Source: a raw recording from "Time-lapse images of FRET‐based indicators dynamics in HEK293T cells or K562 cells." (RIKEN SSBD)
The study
Clustered protocadherins are cell-surface adhesion proteins involved in neuronal self-recognition. Two separately transfected populations of live human HEK293T cells were mixed and imaged 24 h later on an Olympus FV1000 confocal. One expresses mouse protocadherin γB2 with the FRET donor mTurquoise2 in extracellular domain EC1; the other a γB2γA3 chimera (γB2 with EC2-EC3 from γA3) with the acceptor Venus in EC5. Both lack the intracellular domain and have optimized linkers.

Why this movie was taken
It is one of many close-ups of single donor-acceptor cell contacts, made to compare linkers and matched versus mismatched pairs; this pair is mismatched. Top, cyan: donor (405 nm excitation). Bottom, yellow: acceptor excited directly at 515 nm, not a FRET channel. Both panels show the same 27.6 x 7.2 µm field, one plane, 60 frames about 1.04 s apart (0 to 61.6 s). Between frames 10 (9.3 s) and 11 (10.5 s), a full-power 515 nm pulse was aimed at an undrawn 2.8 µm circle, about 72% from the left and 40% from the top of each panel. Donor brightening there would indicate FRET. Images are smoothed and enlarged, with fixed contrast per channel and no drift or fading correction.

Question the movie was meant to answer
Does the donor signal in the targeted spot change after the pulse, compared with the rest of the contact?

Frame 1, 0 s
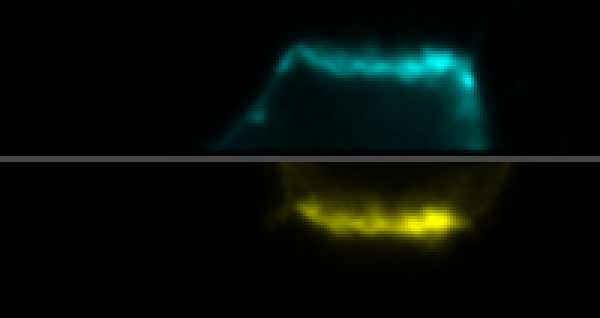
Two HEK293T cells meet at one junction, each carrying a different protocadherin. Clustered protocadherins normally recognise partners on the opposing cell through antiparallel, calcium-dependent binding of EC1-EC4, with EC1 facing EC4 and EC2 facing EC3. Cis pairing on each membrane can then help build these bonds into a lattice. An EC1 donor would sit near a partner's EC5 acceptor. Here the chimera keeps γB2's EC1 and EC4 but carries γA3's EC2-EC3, a mismatch that in other work weakens or abolishes trans binding. Bleaching Venus will test for proximity: any mTurquoise2 being quenched by FRET should brighten.

Before the pulse, the γB2 cell lies below the contact, its mTurquoise2 tracing the junction and both flanks, with a dim interior signal that is probably secretory-pathway protein or out-of-focus membrane. The Venus cell lies above, its free membrane barely visible. Both proteins are concentrated along the junction and share a bright patch near its right end, inside the target area. That suggests some trans retention despite the mismatch, although folded or tilted membrane could brighten both. Donor also collects on the right flank where Venus is scarce, so not all bright donor needs a partner. Shared location at this resolution does not establish FRET.

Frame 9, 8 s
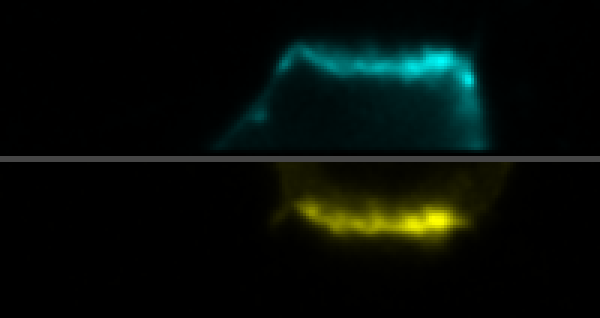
The junction holds steady through the 8 s before the pulse. Both proteins keep the same distribution along the contact, and the shared bright patch at its right end stays in place, as does the donor-rich right flank where Venus is scarce. The two cells are therefore not visibly peeling apart or spreading over each other on this timescale, and Venus dims by about 5%, probably from repeated excitation.

This stability does not show that the molecules are locked together. A patch can keep its brightness while individual protocadherins diffuse in and out at equal rates, and a fixed membrane fold would look equally steady, so the mismatched pair's binding remains untested. It does give a usable baseline: the target's total donor varies by less than 1% between frames, so a sudden mTurquoise2 rise of several per cent confined to the target after Venus is bleached would be hard to blame on cell movement. Only about 1% of the donor patch sits at the display ceiling, so little could be hidden there.

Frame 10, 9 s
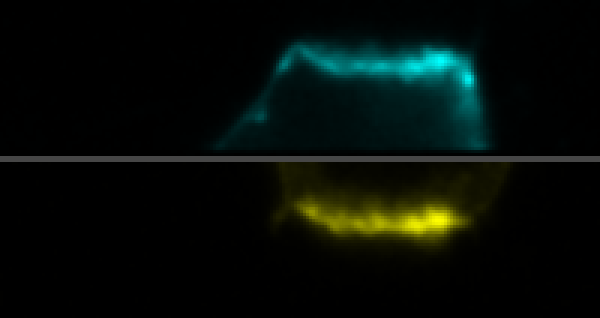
The contact is unchanged in this last frame before the pulse. The γB2 and γB2γA3 cells keep the same junction outline, and Venus still shows its bright patch inside the target, with weaker clumps along the rest of the contact. The slight differences between clumps are no larger than flicker between neighbouring frames, so they give no evidence of protocadherin clusters forming, merging or moving.

The persistence of this uneven pattern for about 9 s suggests that whatever sets it, whether clustered protein or folds in the apposed membranes, turns over more slowly than that. Venus in the target is still unbleached, so any energy transfer from mTurquoise2 would still be hidden in a steady donor signal. The donor-rich right flank, where Venus is scarce, and the junction left of the target can serve as comparisons once the acceptor is removed.

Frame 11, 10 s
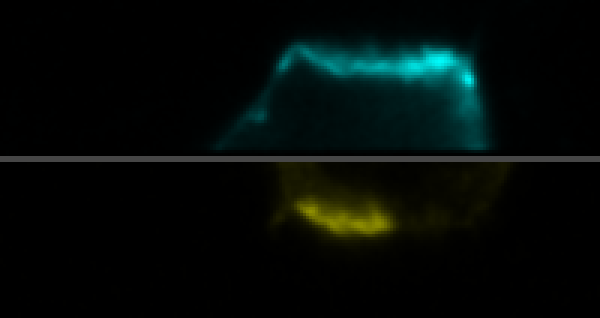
The pulse has destroyed Venus fluorescence on the γB2γA3 cell within the target, while the protocadherin molecules themselves presumably remain in the membrane. Venus drops to about a tenth of its level across the right end of the contact, yet the γB2 cell's mTurquoise2 still traces the same junction, so the acceptor was bleached rather than the cells pulled apart. The loss ends sharply at the surviving Venus to the left, so little unbleached chimera has moved in within about a second. That surviving stretch is somewhat dimmer, most of all beside the edge, probably from stray pulse light, with some exchange across the edge possible.

With the acceptor gone, mTurquoise2 paired within FRET range should brighten at once. The donor in the target rises by only about 1%, close to frame-to-frame flicker. In two matched γB2 contacts from the same dataset, the same pulse raised target donor by about 20-30% within one frame. Large dequenching is therefore absent here, as expected if the EC2-EC3 mismatch limits trans binding, but weak FRET cannot be excluded from one frame.

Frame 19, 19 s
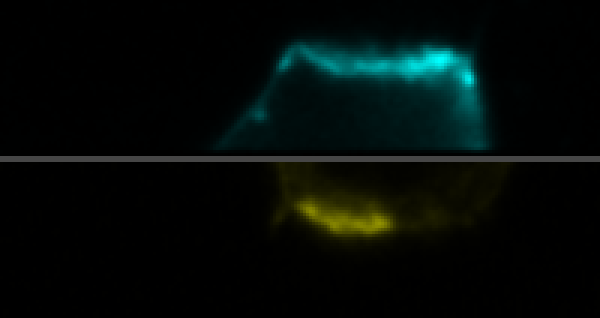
The γB2γA3 cell returns only a small pool of chimera to the bleached membrane. Venus in the target climbs from about 9% to 11% of its pre-pulse level within some 4 s, then stays flat to 19 s as a faint, patchy haze, and its boundary with the surviving stretch is still sharp. A freely diffusing membrane protein would typically blur such an edge and noticeably refill a patch this size within several seconds, so most chimera at the contact is probably held in place. This weakens the idea that folded membrane alone made the Venus patch bright. With the intracellular domain removed, direct cytoskeletal anchoring through it is unlikely. Residual trans binding, cis assembly or crowding between the membranes could restrain the protein, and the dim free membrane offers few replacements.

On the γB2 cell, mTurquoise2 in the target keeps its pattern and has settled only 1-2% above its pre-pulse level, just beyond flicker, while the contact to the left has lost about 2%. So small a difference could be weak dequenching or slight movement of the contact, and is about a tenth of the rise in matched γB2 contacts. Because Venus has stayed bleached, refilling acceptor is unlikely to be re-quenching much donor. Retention with so little dequenching suggests few close donor-acceptor pairs.

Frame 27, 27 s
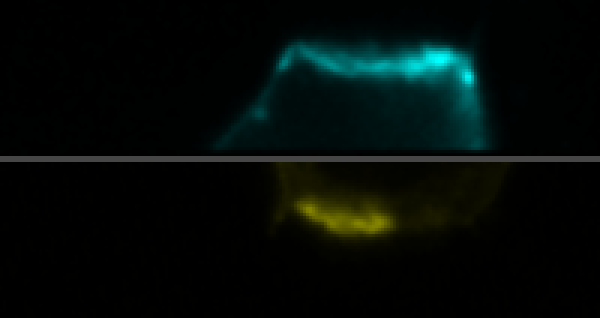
The lack of Venus recovery now says more about the chimera. Seventeen seconds after the pulse, the γB2γA3 cell still has a distinct edge between surviving and bleached chimera, and the target holds only a faint Venus haze, about as dim as the cell's free membrane. One possible reading is that a small mobile pool has spread back to free-membrane levels, while the protein enriched at the contact exchanges far more slowly. The surviving stretch dims slightly with no matching gain in the target, which fits fading from repeated excitation better than chimera moving across the edge.

The contact itself is slowly changing shape: its right end has crept about 0.1 µm toward the γB2γA3 cell since the start, while its middle has stayed put. The γB2 cell's mTurquoise2 keeps its patches, and total donor in the target remains 1-2% above its pre-pulse level with no further rise. Since dequenching should have been immediate, this later steadiness mainly shows that no delayed donor rearrangement followed; it adds little new evidence about FRET.

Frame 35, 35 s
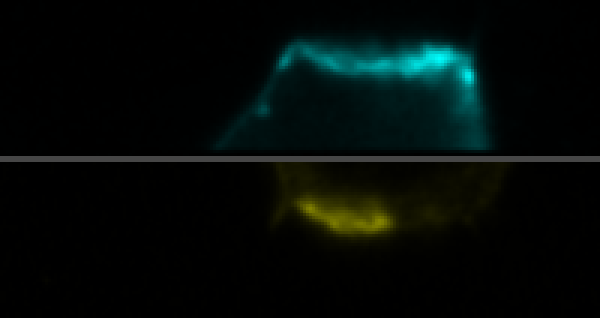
The junction is bowing slowly into the γB2γA3 cell: since the start its right end has advanced nearly 0.2 µm and its left end about 0.1 µm, while the middle has hardly moved. On the γB2 cell's left free membrane, a small mTurquoise2-bright spot creeps faster in the same direction, up toward the contact, covering roughly a quarter of a micrometre in 8 s while the membrane outline around it barely moves. That motion of about 30 nm/s, several times faster than the junction's, looks more like transport than free diffusion over this interval. The spot could be a small membrane fold or protrusion carried by cortical flow, or a vesicle just beneath the surface; one plane cannot tell these apart. It has not reached the junction, so it is not evidence of γB2 being delivered there.

About 25 s after the pulse, the γB2γA3 cell still shows a distinct Venus edge and only haze in the target. This extends the case for slow exchange of the contact-enriched chimera. The γB2 cell's mTurquoise2 in the target shows no new rise, leaving the FRET reading unchanged.

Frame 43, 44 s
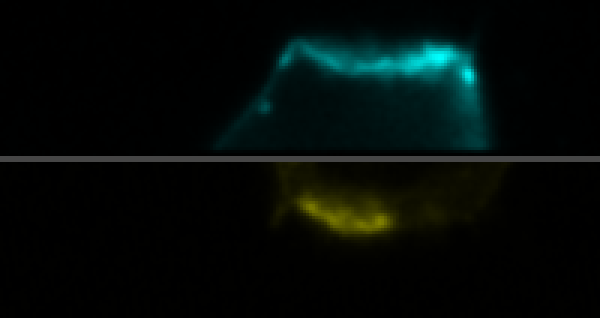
The contact-enriched chimera still hardly exchanges: about 34 s after the pulse, the γB2γA3 cell keeps its distinct Venus edge, and the target holds only the same haze. The surviving stretch fades slightly without the target gaining, as expected from repeated excitation. The longer this lasts, the less it looks like slow diffusion alone and the more like a largely immobile pool, although continued fading would also mask a small recovery. What holds the chimera remains open, since trans binding, cis assembly and crowding could all do so.

The junction keeps bowing into the γB2γA3 cell, its right end now about 0.25 µm and its left end about 0.2 µm from where they began. The mTurquoise2 spot on the γB2 cell's left free membrane has nearly stalled, advancing only about 0.1 µm in 9 s, little more than the nearby end of the junction moved. That weakens the case for steady transport; a membrane fold or tethered vesicle shifting intermittently fits as well. Donor in the target stays close to its pre-pulse level and the right flank's bright clump holds, but the dimmer membrane below that clump has lost about a tenth of its signal since the pulse, through fading or reshaping. There is still no sign of substantial dequenching.

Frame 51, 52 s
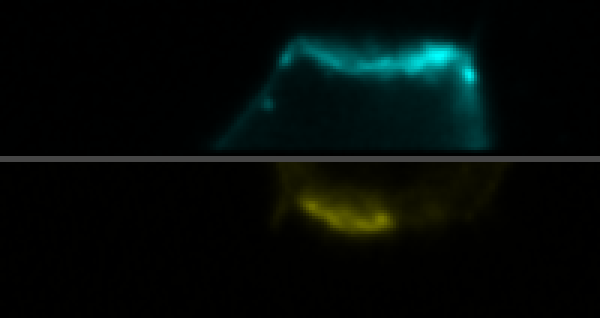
The γB2 cell's small mTurquoise2 spot on the left free membrane has moved again, staying almost still until about 48 s and then advancing roughly 0.2 µm toward the contact, while the nearby outline shifts far less. This pause-and-go motion supports the intermittent shifting suggested earlier over steady flow. A tethered vesicle that binds and releases its track could do this, and so could a small fold tugged by the cortex. It is still well short of the junction, so it shows no delivery of γB2 there.

The junction continues to bow into the γB2γA3 cell, its ends now about 0.3 µm from where they began. That cell still has not refilled the target about 42 s after the pulse. The Venus edge stays distinct while the surviving stretch dims a little further, probably through fading, which fits a largely immobile pool at the contact. The γB2 cell's donor in the target shows no new rise, and the lower right flank remains dimmer than before the pulse, so the interval adds no evidence for FRET.

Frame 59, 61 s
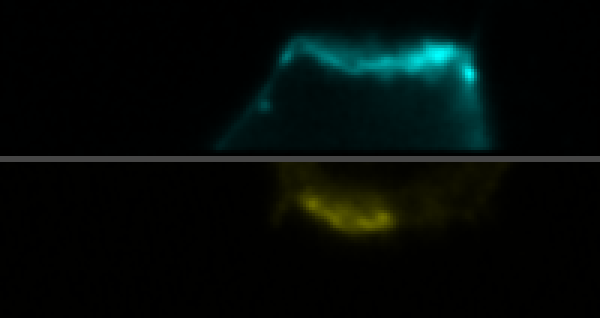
The γB2 cell's small mTurquoise2 spot has reversed, slipping roughly 0.2 µm back along the left free membrane, away from the contact, from about 54 s. The nearby end of the junction meanwhile kept edging the other way, so the spot is not simply carried by the bending cell surface, and the back-and-forth argues against steady cortical flow. A tethered vesicle or a wobbling membrane fold remains plausible, and no γB2 delivery to the junction was seen.

About 51 s after the pulse, the γB2γA3 cell still has a recognisable Venus edge and only haze in the target, while the surviving stretch keeps fading slightly. Over this window, most contact-enriched chimera therefore appears largely immobile, whatever retains it.

On the γB2 cell, total mTurquoise2 in the target is within about 2% of its pre-pulse level, while the rest of the contact has lost about 3-4% and the lower right flank over a tenth. The movie thus shows no large target-specific dequenching, consistent with few donor-acceptor pairs within FRET range, as the EC2-EC3 mismatch would predict. A difference of a few per cent between target and neighbouring contact, at a junction that is changing shape, leaves weak FRET or limited trans binding possible.

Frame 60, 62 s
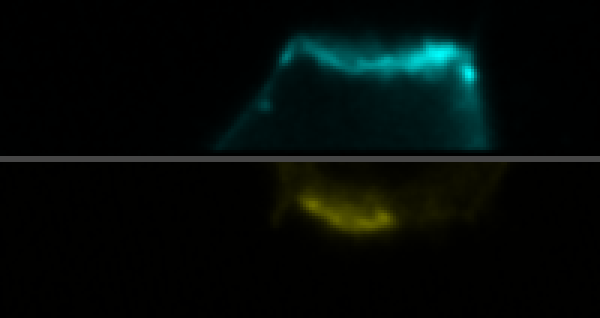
The contact does not visibly change in this last second. On the γB2 cell, mTurquoise2 keeps the same patches in the target and on the right flank, and the small spot on the left free membrane stays where it had slipped back to, slightly dimmer but within flicker. On the γB2γA3 cell, the surviving Venus still ends at a recognisable edge beside the haze in the target, about 52 s after the pulse.

The movie therefore ends with two separate findings. The contact-enriched chimera is retained and exchanges slowly, but bleaching its Venus released at most about 2% more donor signal in the target, against 20-30% in matched γB2 contacts from the same dataset. Being held at the contact need not mean being bound in trans: cis assembly or crowding could slow the chimera without bringing γB2's EC1 close to its EC5. Unpaired donor could also dilute a small FRET change, so many contacts of this pair, corrected for movement and fading, would be needed to settle whether weak trans binding remains.

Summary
Clustered protocadherins bind matching partners on the opposing cell through antiparallel EC1-EC4 contacts, so swapping γA3's EC2-EC3 into γB2 should weaken trans binding. From 0 to 9.3 s, γB2-mTurquoise2 below and the γB2γA3-Venus chimera above were both enriched along a steady junction, sharing a bright patch at its right end. By 10.5 s the pulse had cut Venus there to about a tenth, while donor still traced the intact contact.

Over the next 51 s, the γB2γA3 cell restored only a faint haze, a gain of about 2-3% of the original signal within some 4 s, and the edge beside surviving Venus stayed sharp. The contact-enriched chimera therefore exchanged slowly, probably restrained by cis assembly, crowding or residual trans binding; fading could hide a small recovery. The γB2 cell's donor in the target rose by at most about 2%. A donor spot on its left free membrane moved intermittently toward the contact, then slipped back from about 54 s. The junction gradually bowed into the γB2γA3 cell, its ends advancing 0.3-0.4 µm and its middle about 0.1 µm.

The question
The donor in the target hardly changes. Between 9.3 and 10.5 s Venus in the target collapses, and over the next several seconds total mTurquoise2 there averages about 1.5-2% above its pre-pulse level, just beyond flicker, while the rest of the contact falls by a similar amount. Two matched γB2 contacts from the dataset jump by 20-30% at once, and a chimera-chimera contact by about 13-17%, so a strong response was detectable. A second mismatched contact showed no clear step, and a third was too unsteady to judge. The patch's fuller look by 52-62 s is mostly reshaping, since its total donor is no higher than just after the pulse. The lower right flank loses over a tenth of its donor during the movie, so it is a poor reference. This fits little FRET from a mismatched pair. Unpaired donor and the moving junction leave weak FRET or limited trans binding possible.

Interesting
First, the contact-enriched chimera barely refills the target between 10 and 62 s, despite lacking its intracellular domain. Matched contacts in the dataset refill just as little, so slow exchange does not by itself distinguish a matched pair from a mismatched one. Extracellular assembly or crowding may hold the chimera. I am fairly confident exchange is slow, but not of the cause. Fading-corrected FRAP at contacts and free membrane, with cis- or trans-interface mutants and calcium removal, would separate these.

Second, γB2 is bright on the right flank where Venus is scarce throughout. It may form cis or same-cell assemblies, or the membrane may simply be folded; confidence in either cause is low. A membrane dye with z-stacks would test folding, and a cis mutant would test assembly.

Third, the γB2 spot on the left free membrane shifts about 0.7 µm by 53 s and partly reverses. The junction's nearby end moves the same way by about 0.3 µm, so some of the advance may be shared bending, but the pauses and reversal are the spot's own. I am confident of the movement, but not whether it is a vesicle or a fold. Faster 3D imaging with endosome markers and a surface-only label, then microtubule or actin inhibitors, could distinguish them.

